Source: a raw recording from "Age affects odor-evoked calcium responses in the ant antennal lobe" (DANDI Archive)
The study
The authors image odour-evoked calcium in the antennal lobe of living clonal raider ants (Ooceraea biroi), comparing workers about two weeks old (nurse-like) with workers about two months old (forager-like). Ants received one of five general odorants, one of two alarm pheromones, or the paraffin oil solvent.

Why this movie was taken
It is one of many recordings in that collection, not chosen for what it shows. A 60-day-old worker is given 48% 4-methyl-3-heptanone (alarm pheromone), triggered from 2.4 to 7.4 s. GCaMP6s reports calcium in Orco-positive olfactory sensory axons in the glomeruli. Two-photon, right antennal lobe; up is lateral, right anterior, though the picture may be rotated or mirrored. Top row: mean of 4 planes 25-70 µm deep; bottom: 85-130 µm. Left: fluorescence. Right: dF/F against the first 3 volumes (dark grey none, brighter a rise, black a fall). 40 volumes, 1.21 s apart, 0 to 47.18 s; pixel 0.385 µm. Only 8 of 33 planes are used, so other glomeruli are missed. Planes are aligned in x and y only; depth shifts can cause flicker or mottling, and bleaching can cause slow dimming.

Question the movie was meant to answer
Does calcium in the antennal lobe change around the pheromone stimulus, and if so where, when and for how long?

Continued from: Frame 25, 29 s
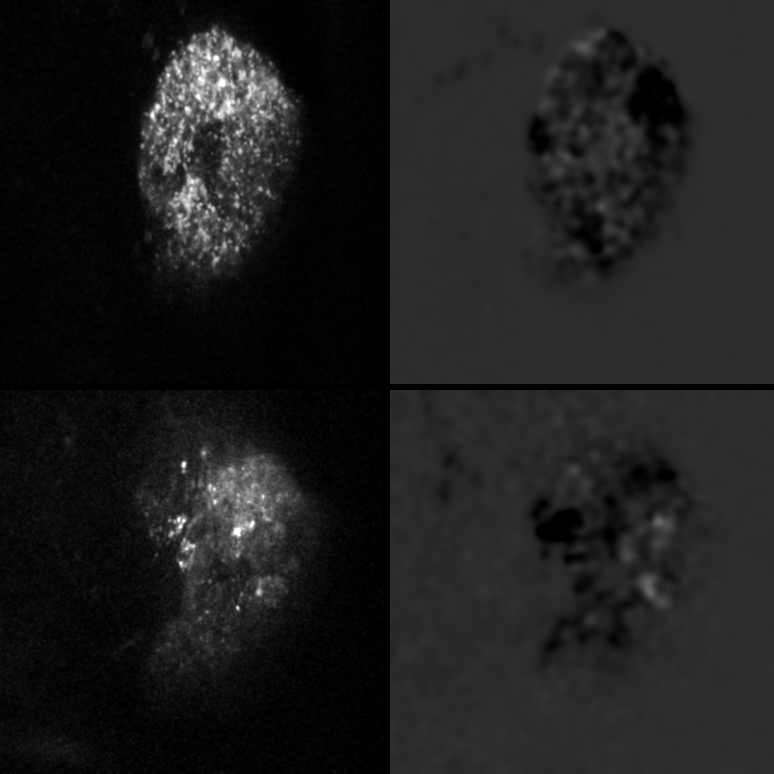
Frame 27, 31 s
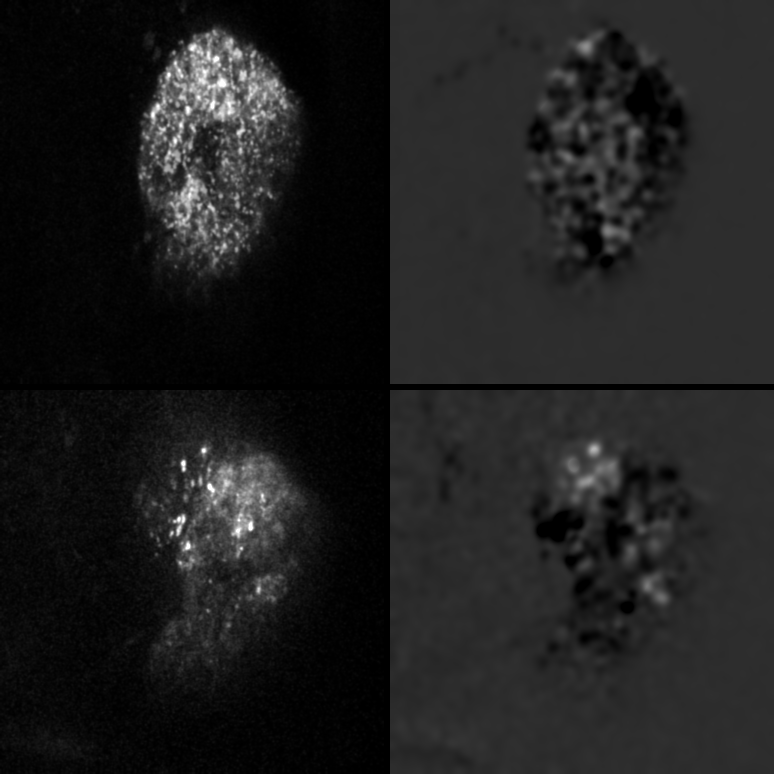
The main patch's sensory axons have stopped losing calcium for now, about 24 seconds after the nominal offset. The brighter part stays near 24% above baseline at 30 and 31 s, and the dimmer part regains some strength. The lobe shifts between these volumes, so the small gain may be positional rather than renewed input.

The lobe briefly comes close to its baseline depth in the shallow planes, then shifts again. At 30 s the shallow mottling almost vanishes, yet the large dark patch at the margin stays compact and solid, with two smaller ones elsewhere on the rim. That strengthens the case for a local fall in presynaptic calcium, perhaps from inhibited receptor neurons or GABAergic presynaptic inhibition. The patch becomes more mottled at 31 s, but its mean stays about a quarter below baseline. Lasting deformation of the rim or shadowing is still possible.

The rise at the deep lobe's nominally lateral edge begins weakly at 30 s, while the shallow endings are nearly aligned, so the two are not tightly coupled. It strengthens at 31 s as new puncta appear and the central cluster changes shape, so uneven movement remains the likelier cause. The nominally anterior focus loses definition in the same step, which therefore does not show decay.

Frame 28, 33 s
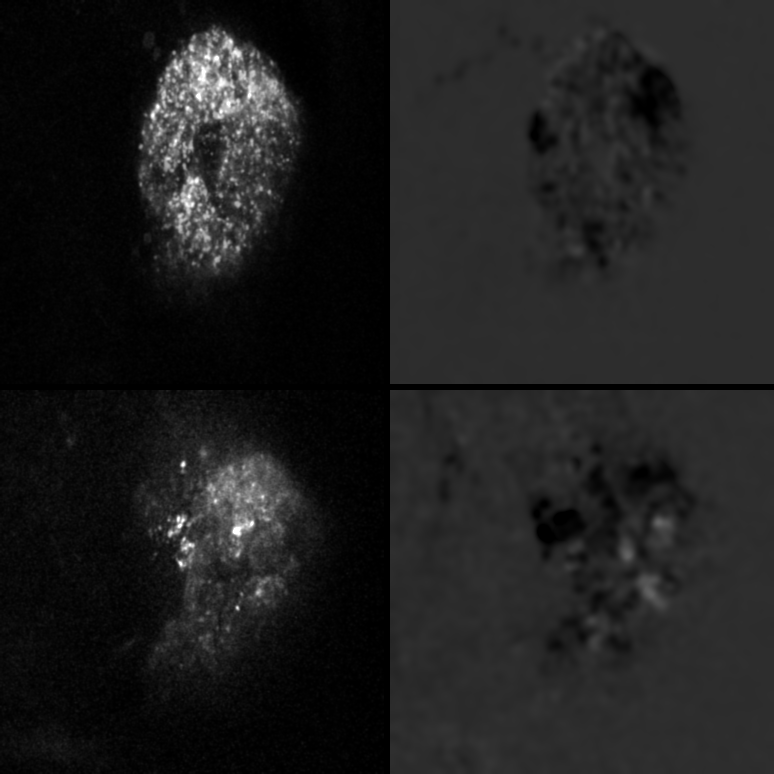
The main patch's sensory axons now show only modestly raised calcium, about 25 seconds after the nominal offset. The lobe swings back toward its baseline depth within about one volume, and at this position the brighter part is about 20% above baseline and the dimmer part about 12%. At 17 and 21 s, with the surroundings in nearly the same place, the brighter part was near 50%, so the fall is real rather than positional. Waning pheromone input best explains it.

Shallow mottling flattens, and the rise at the deep lobe's nominally lateral edge disappears as its bright puncta drop out, again marking that rise as displaced tissue. The nominally anterior focus becomes compact again, as in earlier realignments, which supports a weak second input, but it is now only about half as strong as at 16 s. A small rise beside the central bright cluster is probably residual displacement.

The dark patch at the nominally anterior-lateral shallow margin remains, slightly paler, and a smaller one on the opposite side also survives. A local fall in presynaptic calcium remains possible. However, a dark area over bright deep puncta also persists, and lasting deformation could explain all three.

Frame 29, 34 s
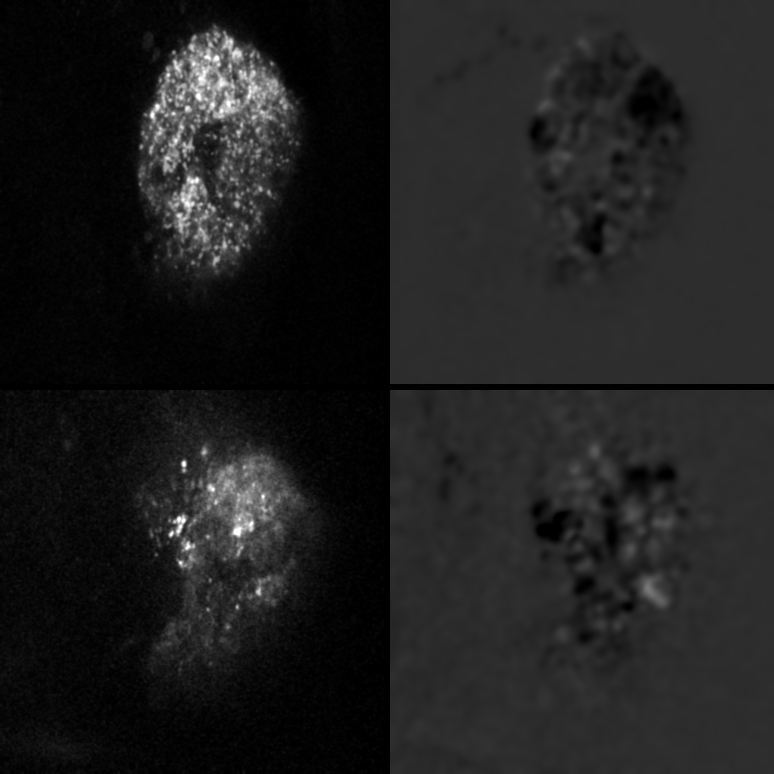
Calcium in the main patch's sensory axons recovers slightly, more than 26 seconds after the nominal offset. The brighter part rises from about 20% to 27% above baseline and the dimmer part from 12% to 23%. The lobe shifts modestly in the same step, and the deep endings around the patch change, so this could be renewed input from residual pheromone or partly a change in position.

The nominally anterior focus instead dims and breaks into several weak rises across the neighbouring deep lobe. Fine mottling returns to the shallow endings, and a few deep puncta and a faint rise reappear at the nominally lateral edge in the same step, so this is probably displacement rather than a sudden loss of the weaker input or recruitment of new glomeruli.

The largest dark patch at the shallow margin stays solid, which keeps a local calcium fall possible. However, the one on the opposite side shrinks while another near the nominally medial end sharpens, so uneven deformation still contributes to these dark patches.

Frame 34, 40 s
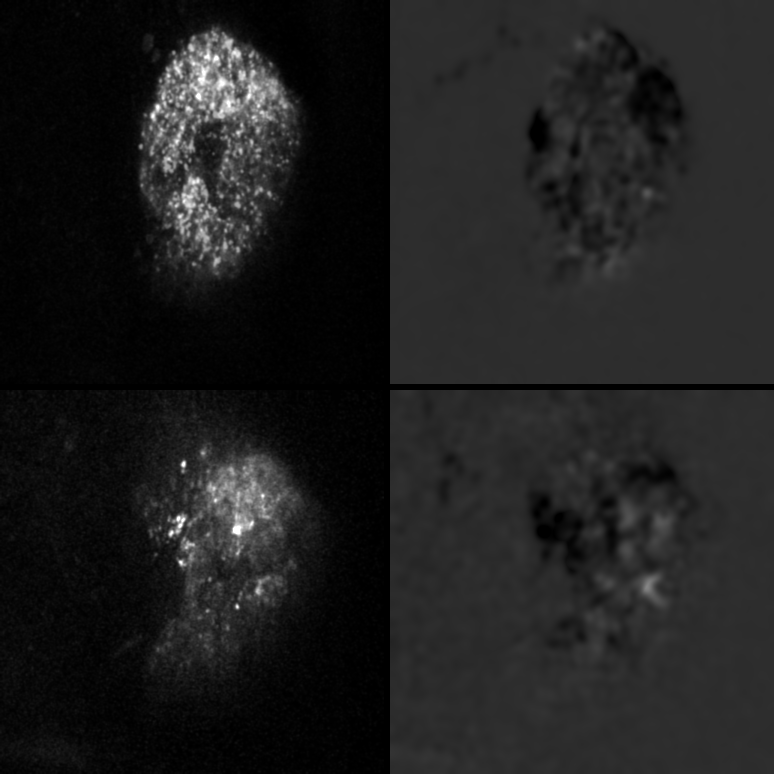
The main patch's sensory axons regain some calcium before weakening again, and stay raised more than 32 seconds after the nominal offset. The brighter part climbs to about 34% above baseline at 35-36 s, well above its low of about 20% at 33 s, though below the earlier plateau. The ant may have met more residual pheromone, for instance by moving its antennae, but a change in depth could also contribute. The patch falls to 25% by 39 s, while the lobe is most displaced, then regains a bright centre and reads 33% at 40 s as the lobe swings back. That dip was therefore mostly positional. The recovered patch is narrower and forked, so some of its endings may be losing calcium, but an incomplete return in depth could also do this.

Shallow mottling builds to 39 s and largely fades within one volume, taking the rise at the nominally lateral edge with it. The nominally anterior rise becomes clearer in the same step, again consistent with a weak second input.

The dark patch near the shallow lobe's nominally medial end grows to 39 s and then vanishes, so it was displaced tissue rather than inhibition. The two at the shallow margin survive, although the larger is now paler and more diffuse, leaving a local calcium fall possible but unproven.

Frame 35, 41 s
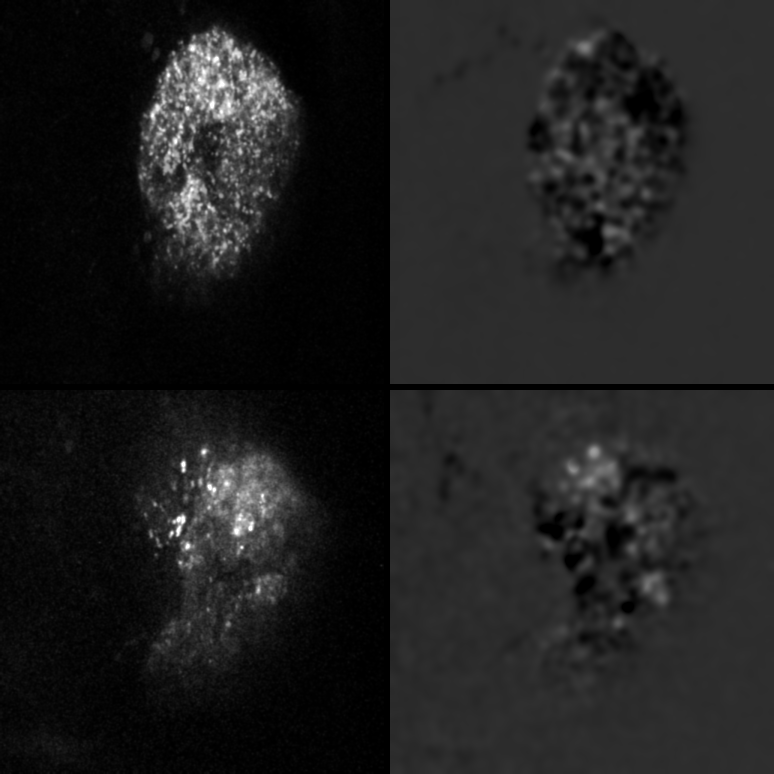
The lobe slips out of its baseline position again within one volume, while the main patch's sensory axons still hold raised calcium nearly 34 seconds after the nominal offset. The narrow, forked patch seen at 40 s becomes broader, dimmer and two-part again. Its forked shape was therefore probably positional, and is weak evidence that some endings were losing calcium. The lower peak cannot be separated from the depth change, so continued, perhaps slowly waning, input remains plausible.

Displaced puncta best explain the strong returning rise at the deep lobe's nominally lateral edge: bright endings reappear there as the central cluster changes shape and mottling spreads through the shallow endings. The nominally anterior rise fades into weak mottling in the same step, so it shows neither decay nor renewed input.

The dark patch near the shallow lobe's nominally medial end returns with this movement, supporting displacement. The two marginal patches become more broken. The larger nevertheless keeps a mean about a fifth below baseline, so its mottled look does not count against a local calcium fall; the smaller one recovers somewhat, which does weaken the case there.

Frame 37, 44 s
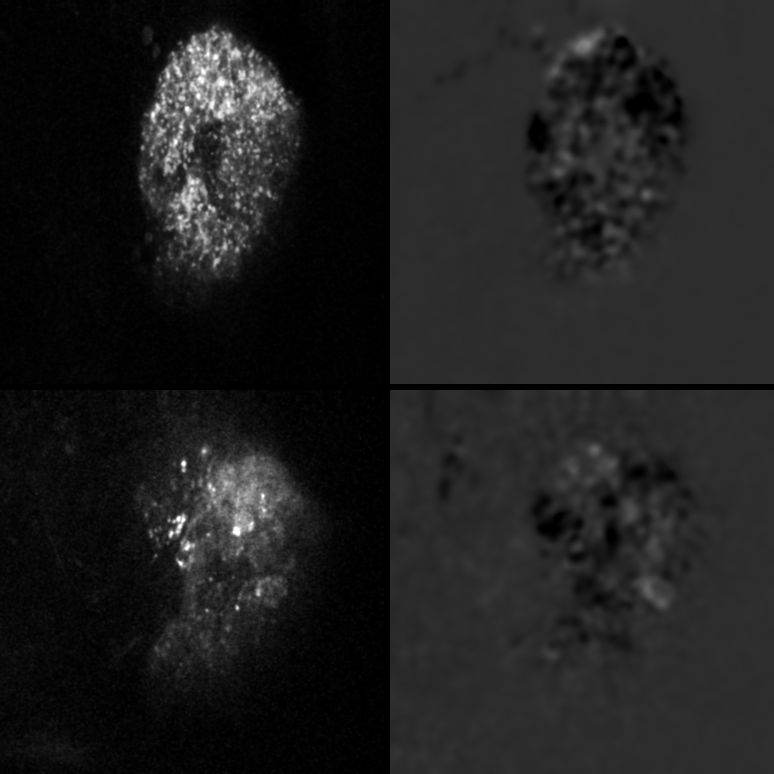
The main patch's sensory axons still hold raised calcium about 36 seconds after the nominal offset. The patch changes little at 42 s, while the lobe stays displaced, then becomes more compact and even as the lobe swings partly back by 44 s. It does not brighten with this realignment and may be slightly dimmer, which fits slowly waning firing to lingering pheromone, but the return is incomplete.

The rise at the deep lobe's nominally lateral edge strengthens slightly at 42 s, then collapses in one volume as its puncta dim and the shallow mottling softens, again marking displaced tissue. Several deep dark patches shrink in the same step, so they too were largely positional. The nominally anterior rise remains faint and diffuse, so this possible second input may be fading, although depth error could hide it.

The dark patch near the shallow lobe's nominally medial end mostly disappears, while the two at the margin persist and the smaller becomes more solid. Local inhibition there remains possible but unproven.

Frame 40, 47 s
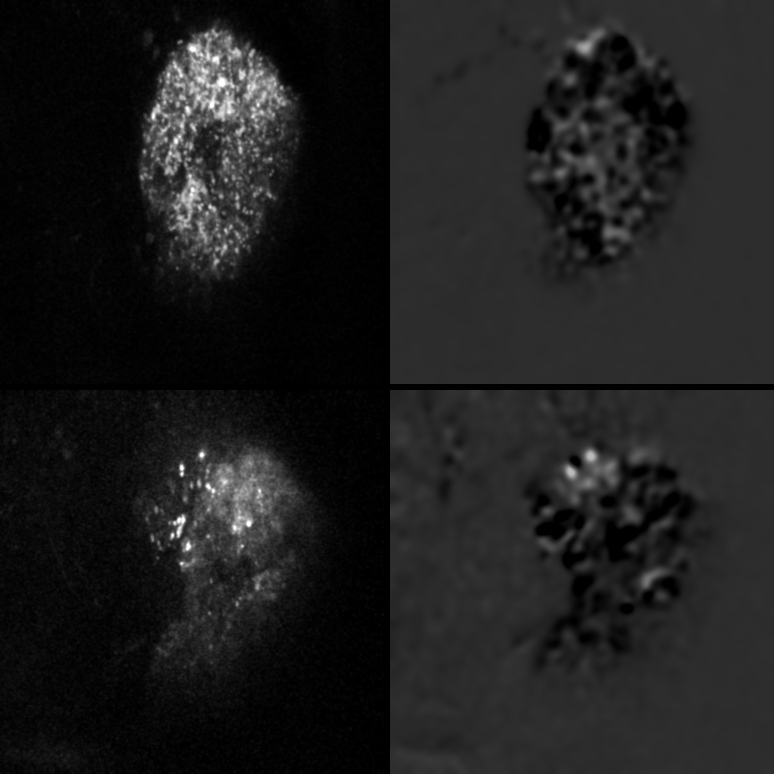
The lobe drifts from its baseline depth through 46 s, then shifts abruptly by 47 s, so the recording ends before the response visibly returns to rest. The main patch's sensory axons still hold raised calcium at 45 s, about 37 seconds after the nominal offset, with the brighter part about 26% above baseline. The patch then dims and fragments, and at 47 s becomes a bright crescent around a dark centre. Deep clusters change shape and dark mottling spreads through both depths in the same step, so this is probably displacement rather than axons switching off.

Returning puncta again explain the nominally lateral rise. The nominally anterior rise is somewhat clearer at 45 s, then is mostly lost in the shift, so a weak second input remains possible. The smaller marginal dark patch stays solid. The larger fragments but keeps a mean about a fifth below baseline, so a lasting local calcium fall remains possible there.

Overall, one compact deep site, most likely a single glomerulus, rises by 5 s, grows to about 13 s, holds to about 23 s, loses more than half its signal by 29-33 s, partly recovers at 35-36 s and then wanes. Lingering pheromone is likely, but depth changes contribute late, and this recording lacks a solvent comparison.

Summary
The antennal lobe receives axons from olfactory neurons in the antenna, which in insects typically converge by receptor type on glomeruli. GCaMP6s here reports calcium in these axons, not in the projection neurons they excite. The lobe was at rest at 0 s. During the 4-methyl-3-heptanone pulse, axons in one compact patch at the nominally anterior edge of the deep lobe were at most faintly active at 4 s and about 20% above baseline by 5 s. Their calcium kept rising after the nominal offset at 7.4 s, peaked near 57% at about 13 s, held to about 23 s, fell to about 20% by 29-33 s, partly recovered to 34% at 35-36 s, and was still about 26% up at 45 s. A weaker, later focus, lateral to this patch, grew between 8 and 11 s, faded over the next 20 s and was often blurred by movement.

The whole lobe jumped in depth at 6 s, then repeatedly left and regained its baseline position, often deforming unevenly. This movement explains most of the shallow mottling and probably the recurring nominally lateral rise. An abrupt shift at 47 s ended the record before visible recovery.

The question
Partly answered. Sensory-axon calcium rises during the stimulus at one deep site, most likely a single glomerulus about 12 µm across; 5 s shows the onset, 13 s the peak, and 16 and 21 s show it lasting. Realignments at 16, 29 and 33 s show both that movement alone is an unlikely cause and that the later fall is real. The rise lasts at least to 45 s, but its end was not recorded, and its shape at 47 s is unreliable. The same ant's other pheromone recording repeats this site and its slow course, and one of two other workers shows a similar deep response; a 3-hexanone recording from this ant shows no clear response at the site, though that lobe moved too. A second, weaker input is only possible. No shallow glomerulus shows a convincing rise, and one shallow site may show a fall. With no solvent comparison and with planes missing, this cannot establish pheromone specificity, the full set of responding glomeruli or an effect of age.

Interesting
1. Calcium outlasts the pulse by more than 37 s. In Drosophila, most glomeruli return to baseline within 20 s of offset (PMC5960692). Lingering pheromone, slow receptor deactivation or prolonged axonal calcium could cause this. An isopropanol recording from a younger ant also decays slowly, so the persistence need not be special to the pheromone. I am sure of the persistence, less of its cause. Antennal recordings with measured odour pulses, across several concentrations, would separate odour clearance from axonal calcium.

2. A dark patch at the shallow lobe's nominally anterior-lateral margin is present from 7 s, stands out at 16 s and lasts to the end, 20-30% below baseline. It keeps its depth through realignments and recurs at the same place in this ant's other pheromone recording, but not as a compact patch with 3-hexanone. It could be inhibited receptor neurons, as odours can cause in Drosophila (PMC5676773), or GABAergic presynaptic inhibition. Confidence is moderate that the local fall is real and low for its cause, because lasting deformation or shadowing remains possible. Co-expressing a calcium-insensitive fluorophore would test for a real fall; blocking GABA receptors would test the mechanism.

3. The lobe starts moving during the pulse and keeps shifting afterwards. This could reflect alarm-related muscle or haemolymph activity, or spontaneous movement. The same ant's lobe also jumps at 6 s with 3-hexanone, so the movement is not specific to the alarm pheromone. Filming antennae and mouthparts during repeated pheromone, solvent and blank trials would test its link to odour.

